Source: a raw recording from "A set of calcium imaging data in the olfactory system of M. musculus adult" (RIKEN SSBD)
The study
Two-photon GCaMP imaging in living adult mice, from sensory neurons to mitral/tufted cells, comparing activity during nasal airflow (natural breathing, artificial sniffing or continuous flow) and during odors at several dilutions.

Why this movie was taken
It is one of many recordings, not chosen for what it shows, and may be uneventful. It shows olfactory bulb mitral/tufted cells (dendrites in glomeruli, inferred; GCaMP variant not recorded). From labels and signals: valeraldehyde 1:1000, one artificial sniff per 0.6 s. Stimulus times are not recorded; the first of six odor presentations is inferred at about 48 s from sampled trials of the series. Both panels show the same 509 x 24 µm strip. Top: fluorescence in gray. Bottom: dF/F against the 41-46 s mean (black no change, red +30%, yellow +80%, white +150% or more, blue -25%, cyan -50%), blurred 4 µm. Frames are means of 3 scans, 0.106 s apart, 41.0-60.8 s of a 315 s recording. No motion or bleaching correction.

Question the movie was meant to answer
Does fluorescence in the strip change with the sniff cycle or around the inferred odor time, and if so where, when and in which direction?

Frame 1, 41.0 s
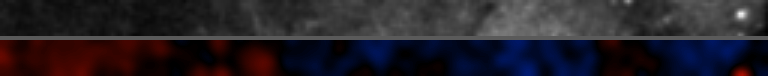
Mitral and tufted cells, the output neurons of the olfactory bulb, each send an apical dendrite into a glomerulus, where axons of sensory neurons expressing the same odorant receptor converge. Sensory glutamate release, amplified by external tufted cells and by excitation among the dendrites, depolarizes the tufts; calcium enters and GCaMP brightens. Periglomerular and granule cells provide inhibition, so an odor can raise or lower output. Airflow alone can also drive the system, because many sensory neurons respond to mechanical pressure as well as odor. Here one artificial sniff per 0.6 s may pace the dendrites before valeraldehyde arrives, inferred near 48 s, and the question is how the odor response stands against that rhythm.

At this moment the dendrites appear to be at rest or in low-level ongoing activity. GCaMP shows diffuse neuropil, brightest in a broad patch that is probably one or more glomerular tufts, plus a compact bright spot that could be a small cell body or process. Signal lies slightly above the baseline mean in the dimmer neuropil and slightly below it across much of the brighter neuropil. These weak, opposite deviations could reflect sniff phase, spontaneous activity, noise or tissue movement; one frame cannot separate them, and none amounts to a strong response.

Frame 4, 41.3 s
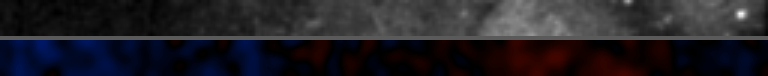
The deviations from baseline swapped sign within 0.3 s, about half of the 0.6 s sniff period. The dimmer neuropil fell from slightly above its baseline to slightly below, while the brighter, probably glomerular neuropil rose from slightly below to slightly above. Most of the swing was over by 41.2 s, and the neuropil near the compact bright spot was already back near baseline by 41.3 s.

If sniffs pace the network, tufts in different glomeruli could be driven at different phases, with calcium entering some while it is cleared from others. The speed allows this: a fast indicator such as GCaMP6f decays in about 150 ms in cortical neurons in vivo and follows sniffs in mitral and tufted cells [PMC7378796], although the variant used here is not recorded. Thin processes brightened or dimmed along with the neuropil around them, which calcium in dendrites would produce, but so would a slight shift through the focal plane. Half a cycle cannot establish a rhythm; the pattern would have to return near 41.6 s. No strong response has appeared.

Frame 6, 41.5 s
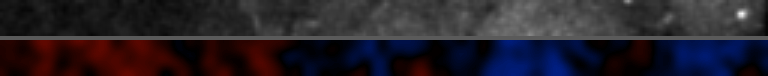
The starting pattern has come back: the dimmer neuropil is again slightly above its baseline, and the brighter, probably glomerular neuropil is again below. The neuropil around the compact bright spot, near baseline at 41.3 s, has now dropped too. Most of the reversal took about 0.1 s, and it held or deepened slightly by 41.5 s.

The changes are only 5-10%, small enough for calcium to enter one set of dendrites and clear from another within a fraction of a sniff. A thin process bordering the dim neuropil brightened together with that neuropil, and fine texture in the bright patch faded together with the patch, as expected if calcium in the dendrites themselves is changing. The compact spot stayed in place, so the tissue did not slide sideways noticeably; a small shift in depth is still possible. The return fits a roughly 0.5-0.6 s cycle, but one cycle cannot separate sniff-driven activity from movement.

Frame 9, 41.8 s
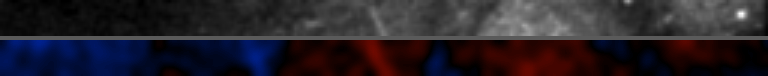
The two neuropil regions have gone into the opposite half of their swing for a second time, which is what sniff-paced dendrites in different glomeruli would do if each were excited at its own moment. Deviations shrink in the dim neuropil by 41.6 s, then reverse: that neuropil is below baseline from 41.7 s, while the bright, probably glomerular patch climbs above it by 41.8 s. The neuropil around the compact spot rises first and is already easing by 41.8 s, the same lead it showed in the previous cycle, so at least three timings coexist in the strip.

One thin process, probably a dendrite, fades with the dim neuropil beside it as a separate oblique one roughly 80 µm away brightens nearly in step with the bright patch, while the compact spot holds its place. Calcium in each process could follow its own circuit; slight tilting of the tissue through focus could also exchange them. The flips near 41.2 and 41.7 s are about 0.5 s apart, compatible at this sampling with the 0.6 s sniff but also with the animal's own breathing.

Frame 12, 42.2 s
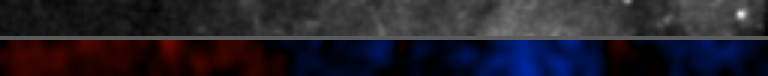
The dendrites have swung back to their starting state for a second time, and they still show no separate odor-like response. GCaMP signal passes close to baseline almost everywhere at 42.0 s. The dim neuropil then rises while the bright, probably glomerular patch falls, and both deviations spread or deepen by 42.2 s. The neuropil around the compact spot again turns first, already dropping at 42.0 s.

The patch falls over several frames, a pace that calcium clearance from its tufts can account for, while the dim neuropil and the thin process at its border take up calcium again. Tilting through focus could mimic part of this, since the tissue may be pushed by each sniff. The baseline averages over these same swings, so a dip below it need not mean inhibition. The two returns, near 41.4 and 42.1 s, are about 0.6-0.7 s apart, matching the sniff period within the sampling, though breathing or another body rhythm remains possible.

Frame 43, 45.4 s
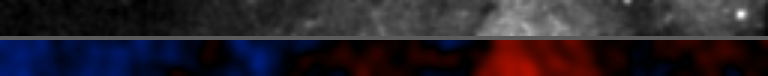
The dendrites are still cycling as at 42.2 s, and they have not moved to a sustained new calcium level. The bright, probably glomerular patch makes its largest swing near 43.1 s, about 23% above baseline, and peaks again near 43.6, 44.3, 44.9 and 45.4 s. The dim neuropil swings roughly opposite, and the spacing is 0.6 s, the sniff period.

The swings come in blocks with sharp borders: the patch, the neuropil around the compact spot and the dim neuropil each keep one timing throughout, while the zones between them barely change. The spot's neighborhood rises about 0.1 s before the patch, at 44.7 and 45.3 s. A rigid focal shift would not easily give each block its own timing; glomeruli excited by airflow at different sniff phases would. In a companion recording of this strip under continuous flow the rhythm is absent, so it depends on pulsed airflow rather than free breathing or heartbeat. Sniff pressure moving the tissue could still contribute. The 45.4 s peak is smaller than the one at 43.1 s, so it is not evidence of an odor response.

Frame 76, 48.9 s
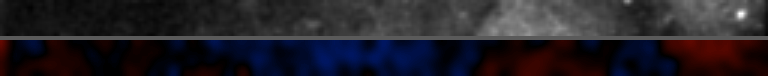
The output dendrites show no clear odor response by 48.9 s, although odor is inferred to have begun near 48 s; they are still cycling with the sniff. The bright, probably glomerular patch peaks near 47.9 s, drops by 48.1 s, peaks more weakly at 48.3-48.5 s, drops again, and is only starting to rise at 48.9 s. The dim neuropil still runs opposite, and the thin process at its border brightens with it near each trough of the patch. Earlier peaks also varied, so the weaker one is not evidence of inhibition.

The compact spot stretches in a single frame at 48.8 s and recovers by 48.9 s, a brief sideways jolt of under 1 µm. It stands out because the spot otherwise holds still. The neuropil around it again rises before the bright patch. Between the dim and bright regions, the neuropil dips below baseline at 48.8-48.9 s, but it has run a few percent low since about 46 s and dipped this far before, so inhibition is not indicated. Odor may simply be late, or this plane's glomeruli insensitive to it.

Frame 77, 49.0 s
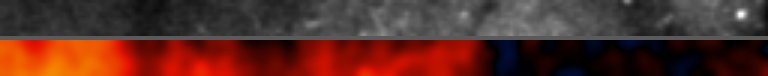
Mitral and tufted dendrites across more than half the strip take in calcium almost at once, probably on the first sniff carrying effective valeraldehyde. Between 48.9 and 49.0 s, GCaMP in the dim neuropil jumps from near baseline to roughly 45-50% above it, and the neuropil between there and the bright patch goes from near or below baseline to about 20-30% above. The dim region's low starting fluorescence affects its percentage lead, so the two cannot be ranked by calcium. Fluorescence visibly rises in both regions, well beyond the earlier swings, while the compact spot stays put, so tissue movement is a poor explanation.

The response stops sharply at the bright, probably glomerular patch, which sits near baseline. Receptor-specific input to different glomeruli would give such borders, and the uneven middle region may span several. The dip at 48.8-48.9 s did not outlast a cycle, so sustained inhibition is not supported. One frame cannot yet exclude a brief jolt; odor-driven calcium should persist.

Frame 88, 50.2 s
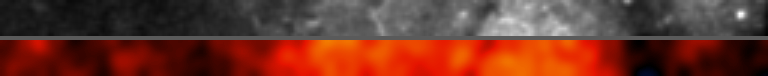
Valeraldehyde has recruited one glomerulus very strongly. Between the dim neuropil and the bright patch, a sharply bounded tuft about 115 µm wide exceeds 150% above baseline at 49.3 s, and processes inside it, probably dendrites, light up in place. The rise persists, so it was not a jolt. The tuft eases at 49.6 s, peaks again near 49.8-49.9 s and eases again; the dim neuropil follows in step.

The bright patch does the reverse. It is slightly low at 49.3 s, jumps to about 28% at 49.6 s as the tuft eases, is back at baseline through the second peak, then reaches about 43% at 50.2 s as the tuft falls to roughly 40%. Lateral inhibition lifting between bursts would produce this alternation, but so would inputs tuned to different moments of each sniff; the patch's low points are no deeper than its ordinary troughs, so suppression is not proven. A companion recording under continuous flow shows the same two peaks and a weaker version of the same alternation. Pulsed nasal airflow is therefore not required for either; pulses in odor delivery or bulb circuitry could set the pace.

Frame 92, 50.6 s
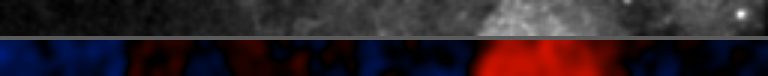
The strongly recruited glomerulus has stopped responding, while its bright neighbor holds on to its calcium. GCaMP in the recruited tuft falls from about 40% above baseline at 50.2 s to about half that at 50.3 s, and is near baseline by 50.5 s. Its bright processes fade in place and the compact spot stays put, so this is mainly calcium leaving the dendrites. A third peak, expected near 50.4 s from the earlier spacing, never comes; odor may have cleared, or adaptation or inhibition may have blocked that sniff's drive.

The bright patch falls more slowly, levelling at about 20-25% from 50.5 s with the same sharp border. Slower sensory input or lost lateral inhibition could explain why its larger, longer response comes as the tuft quiets. Its slight final rise fits the start of its usual sniff peak.

The dim neuropil slips below baseline, by about 6% at 50.6 s. Its own sniff peak was due near 50.5 s, yet the signal kept falling, so some of the dip is probably a real calcium drop.

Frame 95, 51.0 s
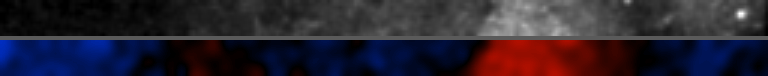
The bright-patch glomerulus keeps its raised calcium while the sniff rhythm rides on top. GCaMP there climbs from about 20-25% above baseline at 50.6 s to roughly 30% at 50.8 s, then drops to about 18% by 51.0 s. The peak falls where the pre-odor cycle predicts one, and the neuropil around the compact spot again rises first, at 50.7 s, so it is the earlier swing on a higher level and no fresh odor response. Sustained excitation or slow calcium clearance could hold that level.

The dim neuropil supports a real calcium drop better than before. It deepens to about 12% below baseline by 50.8 s and stays near there at 51.0 s, below any earlier trough and past the point where its sniff cycle normally turns up. Adapted sensory input or inhibition outlasting the odor response could cause this. A companion recording with continuous flow shows a similar dip at the same time without any rhythm, which argues against sniff-driven movement or chance drift. The strongly recruited tuft is slightly below baseline, close to where it ran just before the odor, without another odor-sized peak, consistent with its drive having ended.

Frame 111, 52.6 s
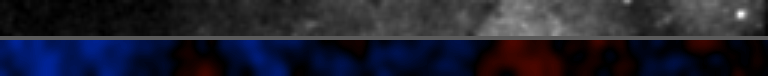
The bright-patch glomerulus has lost its sustained calcium and is back to swinging around baseline, so its late response lasted a little over 1 s from 50.1 s. At 51.1-51.3 s its trough still sits about 5% above baseline instead of 10% below, the last trace of the raised level; the next peak, roughly 15% at 51.4-51.5 s, is no larger than several before the odor. The troughs at 51.8 and 52.3 s are fully below baseline. Peaks return near 52.0 and 52.6 s, the second weaker, with the neuropil around the compact spot again rising first. Fading drive with calcium clearance would explain the loss.

The strongly recruited tuft averages about 5-8% below baseline, but it already ran about 3% low before the odor, so at most a few percent is new. Inhibition or reduced sensory input could cause that, and so could slow drift or bleaching. The dim neuropil still averages about 10% below baseline until 51.8 s, then climbs, reaching near baseline at its 52.3 s sniff peak. Its dip is therefore a real but temporary shift of the whole cycle, compatible with adaptation or inhibition wearing off.

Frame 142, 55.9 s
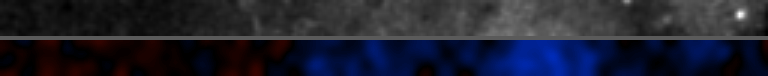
The glomeruli have largely returned to their pre-odor state, with no sign of a second valeraldehyde response. The bright-patch glomerulus swings around baseline, with troughs near 54.8, 55.4 and 55.9 s, a weak peak at 55.1 s and a stronger one, roughly 15% up, at 55.6 s. That spacing of about 0.5-0.6 s still fits the sniff period. The neuropil around the compact spot again leads, and the border process of the dim region brightens with that region near the patch's troughs. The same blocks keep the same order of sniff timing as before the odor, which suggests that the airflow drive to each glomerulus was not lastingly changed by it, if calcium is the main cause.

The dim neuropil once more rises slightly above baseline at 54.8 and 55.9 s, so its post-odor dip has mostly lifted. Recovery argues against bleaching there and is compatible with adaptation or inhibition wearing off. The strongly recruited tuft is slightly low on average and touches baseline at 55.1 s; that is its pre-odor level, so no lasting depression remains there.

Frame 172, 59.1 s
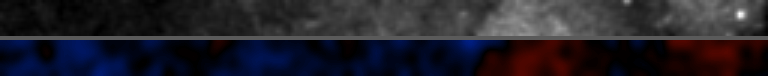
The glomeruli are back in their pre-odor pattern about 10 s after the response began, and valeraldehyde has produced no second one. Between 57.9 and 59.1 s the bright-patch glomerulus swings around baseline, peaking at 58.0 and 58.6-58.7 s with troughs near 58.4 and 59.0 s, still about 0.6 s apart. The dim neuropil and its border process brighten in the patch's troughs, so the opposed sniff timing of the two regions persists.

The strongly recruited tuft rises partly above baseline at 58.0 s and is slightly low in most other phases, averaging the same few percent below baseline as just before the odor. There is no steady bleaching, and inhibition or adaptation, if it deepened the earlier dip, has worn off.

The neuropil around the compact spot leads clearly at 57.9 s, but barely rises at 58.6 s and rises together with the patch at 59.1 s. Single sniffs therefore vary in strength and order here, as airflow-driven input or small movements both could. The lead is a tendency, not a rule for each sniff.

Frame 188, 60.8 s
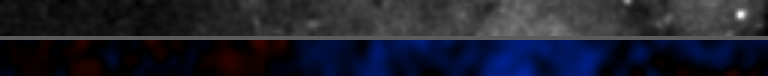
The glomeruli finish as they began, cycling around their pre-odor calcium level, with no second valeraldehyde response by 60.8 s. The bright-patch glomerulus peaks near 59.7 and 60.4 s and dips near 60.1 and 60.7 s, still about 0.6 s apart. The dim neuropil and its border process brighten at both dips. Thirty-odd sniffs have now passed with each block holding its own timing, which fits airflow-driven calcium at glomerulus-specific phases better than the tissue moving as one piece; some sniff-linked movement may add to it.

The strongly recruited tuft climbs modestly above baseline at 60.4-60.5 s as an oblique process brightens inside it, then slips slightly low again. The neuropil around the compact spot does not lead at this peak: at 60.3 s it is near baseline while the patch is already up, though it falls first at 60.5 s. One reversed cycle is not enough to overturn its usual small lead.

The one clear odor signal remains the 49.0 s to about 51.2 s sequence, strong in one glomerulus and weaker, alternating and longer in its neighbor.

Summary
Olfactory sensory axons carrying one receptor type converge on a glomerulus and excite mitral and tufted cell dendrites. Calcium entering the dendrites brightens GCaMP, while local inhibitory cells limit that output. From 41.0 to 48.9 s the strip cycled weakly with the sniff: the bright, probably glomerular patch (about ±11%), the neuropil around a compact bright spot and the dim neuropil (each about ±7%) swung every 0.60 s, each with its own timing and sharp borders.

At 49.0 s more than half the strip took in calcium almost at once. One sharply bounded tuft, the size of a glomerulus, exceeded 150% above baseline at 49.3 s, peaked again near 49.8-49.9 s and was back near baseline by 50.5 s. The bright patch alternated with it: about 28% up at 49.6 s between the two peaks, back at baseline during the second, then about 43% at 50.2 s as the tuft fell. It held a raised level until about 51.0 s, with a small remnant to about 51.3 s. The dim neuropil dipped about 10% below baseline afterward and mostly recovered. The rhythm then continued to 60.8 s without a second response.

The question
Yes on both counts, with limits on cause. Around the inferred odor time, fluorescence clearly rises: in the dim neuropil and middle region at 49.0 s, most strongly in one tuft at 49.3 s, and in the bright patch at 49.6 s and again from about 50.1 s. This is about 1 s after the inferred onset, but stimulus times are not recorded. The companion recording under continuous flow shows the same sequence at nearly the same times, so it is not a chance event. A fall follows in the dim neuropil, clearest at 50.8-51.5 s.

Fluorescence also changes every 0.60 s throughout, with the dim neuropil and the bright patch nearly opposite. The continuous-flow companion lacks this rhythm in the same strip, so it depends on pulsed airflow. Its sharp, glomerulus-sized blocks and fixed, different phases, with little sideways movement of the compact spot, favor airflow-driven calcium. Tissue pushed by each sniff would also vanish under continuous flow, so movement in depth is not fully excluded.

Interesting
1. Each region keeps its own sniff phase before and after the odor: the spot's neighborhood leads the patch by slightly under 0.1 s, and the dim neuropil runs nearly opposite. Airflow responses differ between glomeruli in other work [PMC13116878], and GCaMP can follow sniffs in these cells [PMC7378796]. I am moderately confident this is calcium. A calcium-insensitive reference fluorophore would settle it.

2. The recruited tuft peaks twice, about 0.5-0.6 s apart, and the bright patch rises whenever it eases. Both patterns recur under continuous flow, the alternation more weakly, so pulsed nasal airflow alone cannot explain them; pulses in odor delivery, lateral inhibition or different input timing could. Elsewhere, suppression of mitral/tufted calcium mostly followed reduced glutamate input, with little evidence for lateral inhibition [PMC8059884]. I am sure of the order but not of the cause. Valve times, sensory axon imaging and local block of inhibition would separate these.

3. The dim neuropil falls below baseline after its response and is mostly back by 54.8-55.9 s. The continuous-flow companion shows a similar dip, about 9% at 51 s, without any rhythm, so drift or focus is unlikely. Adaptation or inhibition outlasting the odor would explain it. My confidence is moderate that the drop is real and low on its cause.

